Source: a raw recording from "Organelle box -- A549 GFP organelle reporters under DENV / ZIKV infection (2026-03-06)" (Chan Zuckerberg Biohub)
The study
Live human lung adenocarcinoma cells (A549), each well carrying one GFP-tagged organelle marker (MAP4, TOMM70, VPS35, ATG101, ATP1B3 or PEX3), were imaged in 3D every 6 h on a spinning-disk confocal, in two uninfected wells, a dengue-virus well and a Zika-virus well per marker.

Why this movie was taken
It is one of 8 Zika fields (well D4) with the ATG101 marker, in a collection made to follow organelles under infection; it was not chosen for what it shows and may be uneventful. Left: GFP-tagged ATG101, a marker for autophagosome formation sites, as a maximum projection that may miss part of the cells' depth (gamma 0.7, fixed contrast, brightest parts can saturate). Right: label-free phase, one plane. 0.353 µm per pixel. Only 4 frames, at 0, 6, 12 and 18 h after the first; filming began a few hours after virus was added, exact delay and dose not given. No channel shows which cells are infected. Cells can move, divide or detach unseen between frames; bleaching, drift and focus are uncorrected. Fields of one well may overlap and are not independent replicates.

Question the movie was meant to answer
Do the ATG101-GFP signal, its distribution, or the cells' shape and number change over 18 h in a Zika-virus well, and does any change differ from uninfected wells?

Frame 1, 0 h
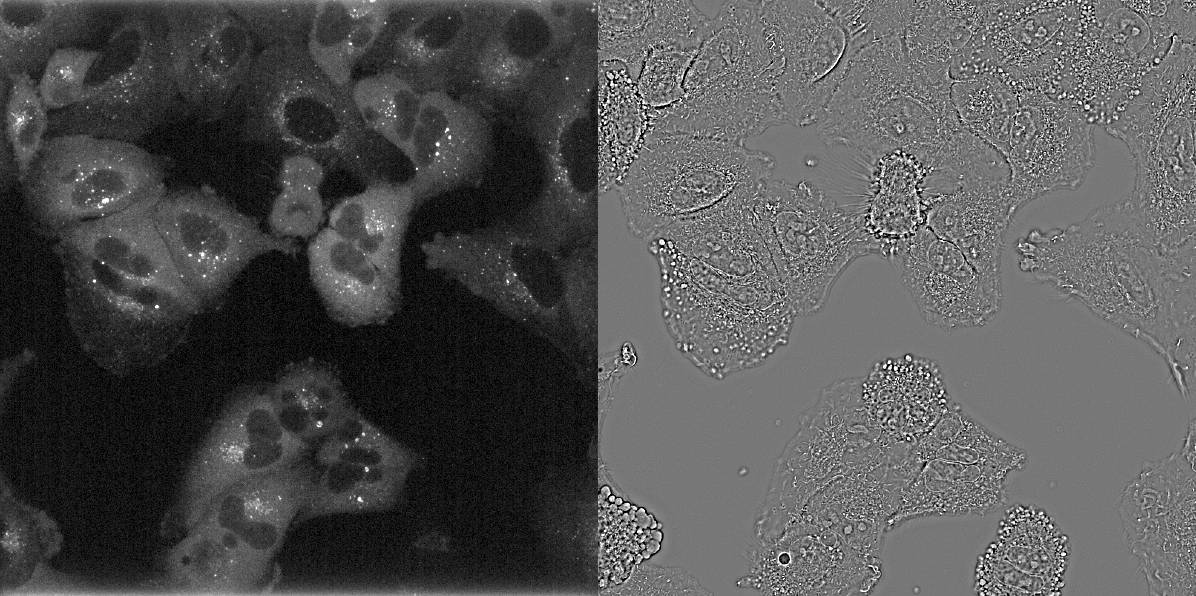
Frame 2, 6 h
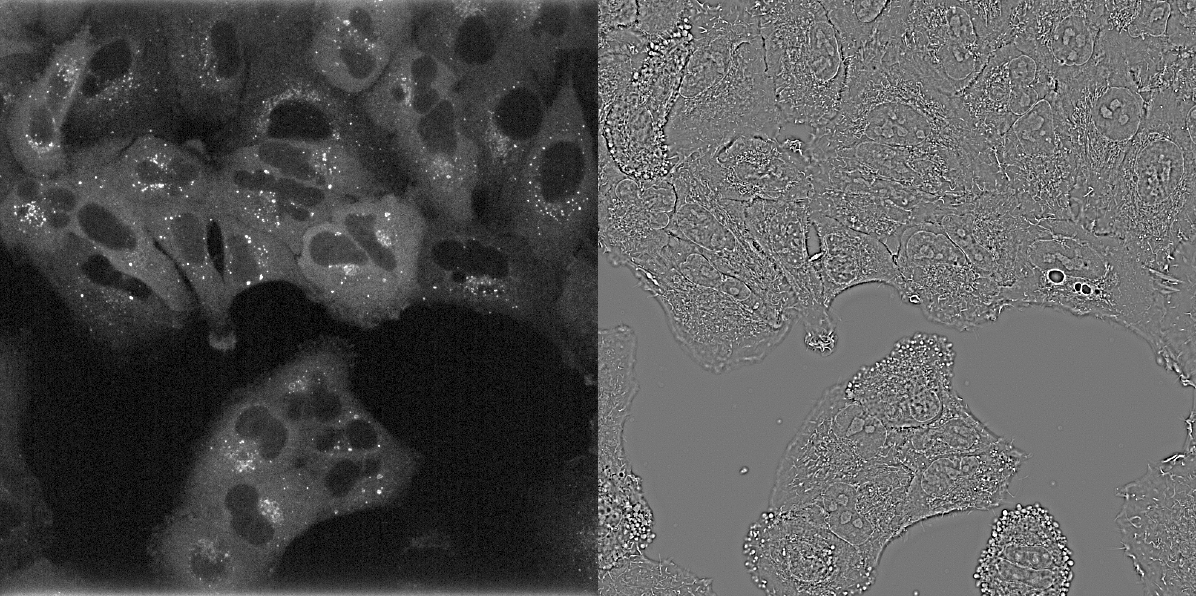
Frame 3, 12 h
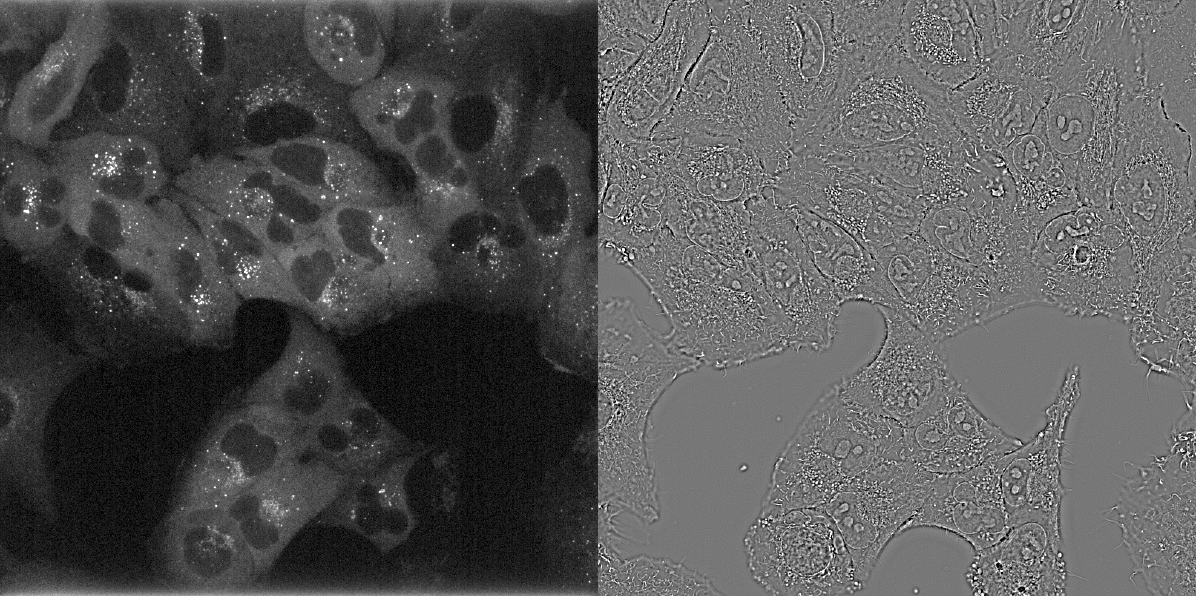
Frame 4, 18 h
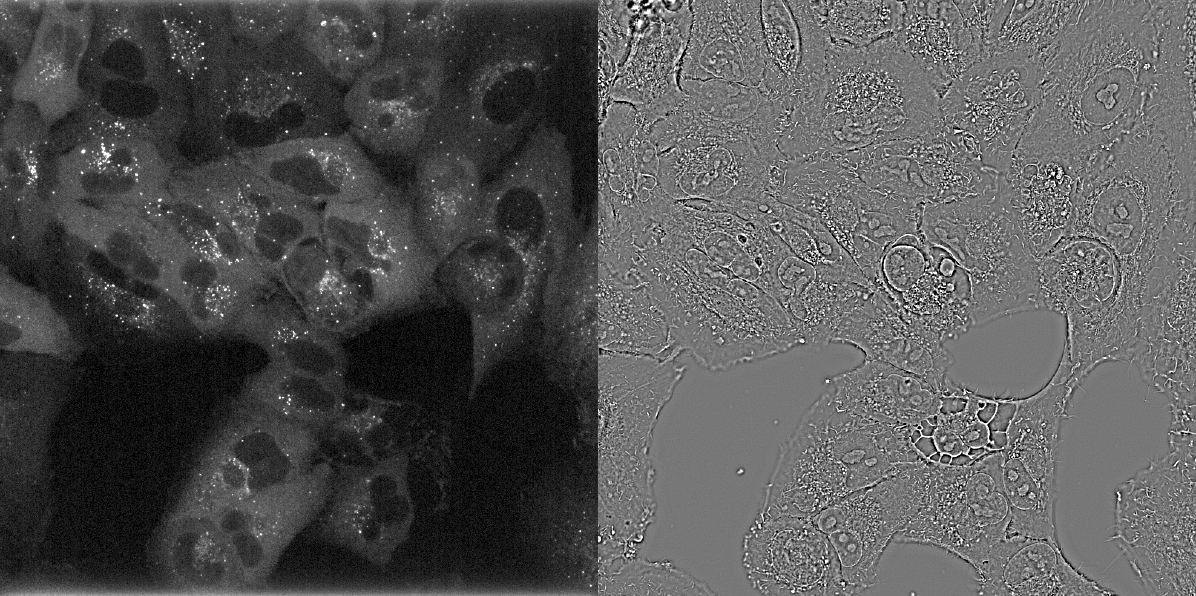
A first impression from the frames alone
A spread cell becomes ringed by large, clear polygonal compartments while its ATG101 puncta stay close to the nuclei. The cell is spread and free of vacuoles at 12 h. At 18 h its cytoplasm and puncta are drawn in around the nuclei, and several clear, tightly packed compartments with sharp phase borders surround them. From other work, Zika can cause vacuolation from swollen ER. The compartments show no obvious ATG101 coat, which would fit swelling without autophagic engagement. That is inference: gaps in a retracting cell over a dim neighbour, or swollen endosomes, could look the same. Infection is unmarked and only one such cell is seen.

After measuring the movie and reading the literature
Clear compartments ring shrunken cells in Zika well
By the last frame, three lung cells in two of three Zika-well fields are ringed by clear, packed compartments that look like vacuoles but could be gaps at the cell's edge; no such cell was seen in two uninfected fields and one dengue field, too few to show that the virus is the cause.

What these movies cannot test comes first: infection is unmarked, there is no membrane or ER marker, and the 3D stacks are not available. So neither cause nor origin is shown, and whether the compartments lie inside the cell stays open.

The observation holds. At 12 h a binucleate cell in the ZIKV_3 field is flat and unvacuolated. At 18 h its organelles and ATG101 puncta sit around the nuclei inside a ring of about a dozen clear compartments sharing thin walls. Three could be measured, at 11 to 45 square micrometres.

It is not unique, as the first reader thought. ZIKV_7 has two more such cells at 18 h and one doubtful one. The count is three cells in 2 of 3 Zika fields, against none in 3 non-Zika fields (two uninfected, one dengue). By field that is P = 0.2, from one Zika well and unblinded viewing, since my detectors were unspecific or missed the visible cells. It does not show a virus effect.

Are these vacuoles, or gaps beside a contracted cell? In all 11 boxes from the three cells, compartments carry more GFP than modelled haze, and true gaps do not. Thin GFP-bearing rims close some compartments towards the medium, and retracting cells elsewhere show open medium with spikes. Against this, the gap controls were part of the fit, GFP levels match those of a neighbour's thin sheet, part of the ring lies on ground empty at 12 h, phase texture does not discriminate, and the doubtful cell sits at gap level. The maximum projection mixes heights, so a neighbour over a gap would give the same reading. I put vacuoles at about 55% and gaps at about 40%.

No ATG101 coat is visible, but some ZIKV_7 puncta touch compartment walls, and a projection could hide a thin coat. Non-engagement of autophagy is not shown; central puncta may simply follow the displaced cytoplasm.

The nearest paper opened describes paraptosis-like vacuolation in Zika-infected myoblasts without autophagic alterations (PMC7508361); others report vacuoles in neural progenitors. The original ER-vacuole report could not be opened. In A549, the Zika paper I opened describes rounding, with no vacuoles in the passages returned, while a drug can give macropinosome vacuoles.

Verdict: a real change in three cells, plausibly a new case of a known Zika effect, unproven. The stacks, a blind count over all fields, the ATP1B3 wells and a virus stain would decide.

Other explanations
1) Gaps between a contracted cell and neighbours, spanned by tethers or an overlying sheet: about 40%. FOR: peripheral position, contracted organelle zone, part of ring cell-free at 12 h, GFP near neighbour-sheet levels, doubtful cell at gap level. AGAINST: retracting cells in DENV_1 12 h and uninfected2_3 0 h show open medium and spikes, not packed closed walls; rims on the medium side; stacked compartments.
2) Macropinosome or endosome vacuoles, about 20% overall, a sub-case of vacuoles. FOR: A549 cells form them under a drug. AGAINST: described there as round; no tracer here.
3) Stress or dying cells unrelated to virus, about 25% overall, overlapping 1 and 2. FOR: 3 cells, one well, infection unmarked, P = 0.2. AGAINST: none seen in 3 non-Zika fields, which is weak.
4) Imaging artefact, under 5%. The main outlines are present in single-plane phase and in GFP, though dim right-hand ZIKV_3 walls are not traced in GFP. The projection did not create the phase rings, but it does mix cells at different heights and could by itself explain the GFP inside compartments and hide a thin coat.
Figures overlap and do not sum to 100%.

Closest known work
Nearest opened: PMC7508361 (opened, passages), Zika in human myoblasts: strong, paraptosis-like vacuolation, and at 48 h no alteration typical of autophagy by EM. Same: large vacuoles without autophagic sign. Differs: muscle cells, fixed EM, infection known, later. Left as new here: only that such a ring is seen live in A549 with ATG101-GFP, if these are vacuoles at all.
Original claim: Monel et al. 2017 (PMC5470047), attempted, not in the open collection; known only through citing papers: ER-derived vacuolation in HeLa, fibroblasts and astrocytes.
PMC6971992 (opened, passages): review of that result. PMC9555206 and PMC7697661 (opened, passages): vacuoles in Zika-infected neural progenitors; the latter calls some autophagic, a contrast. PMC9431523 (opened, passages): Zika in A549, impedance falls from about 24 h with rounding; no 'vacuol' match in returned passages, so it does not support vacuolation in A549. PMC9267113 (opened, passages): drug-induced macropinosome vacuoles in A549. PMC5583673 (opened): no match for 'vacuol'. PMC9640912 and PMC10754076: search hits only, ER remodelling in flavivirus infection.

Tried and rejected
Ridge-and-hole detector: finds the ZIKV_3 cell but also blebs and debris in several wells, including uninfected; unspecific. Stricter detector: missed the visible cells, so its zeros were discarded. Absence in controls rests on the eye. Phase texture: does not discriminate. Most seeds, including both true-gap controls, leaked in segmentation, so no wall or size comparison with gaps was obtained. Look-alikes excluded by eye: ruffled mesh in uninfected1_1 12 h, slit gaps in ZIKV_1 18 h, spiky retracting cells in DENV_1. Folders other5 and other10 were in the sandbox without my opening them; not used, because of the five-movie limit and unverified identity.

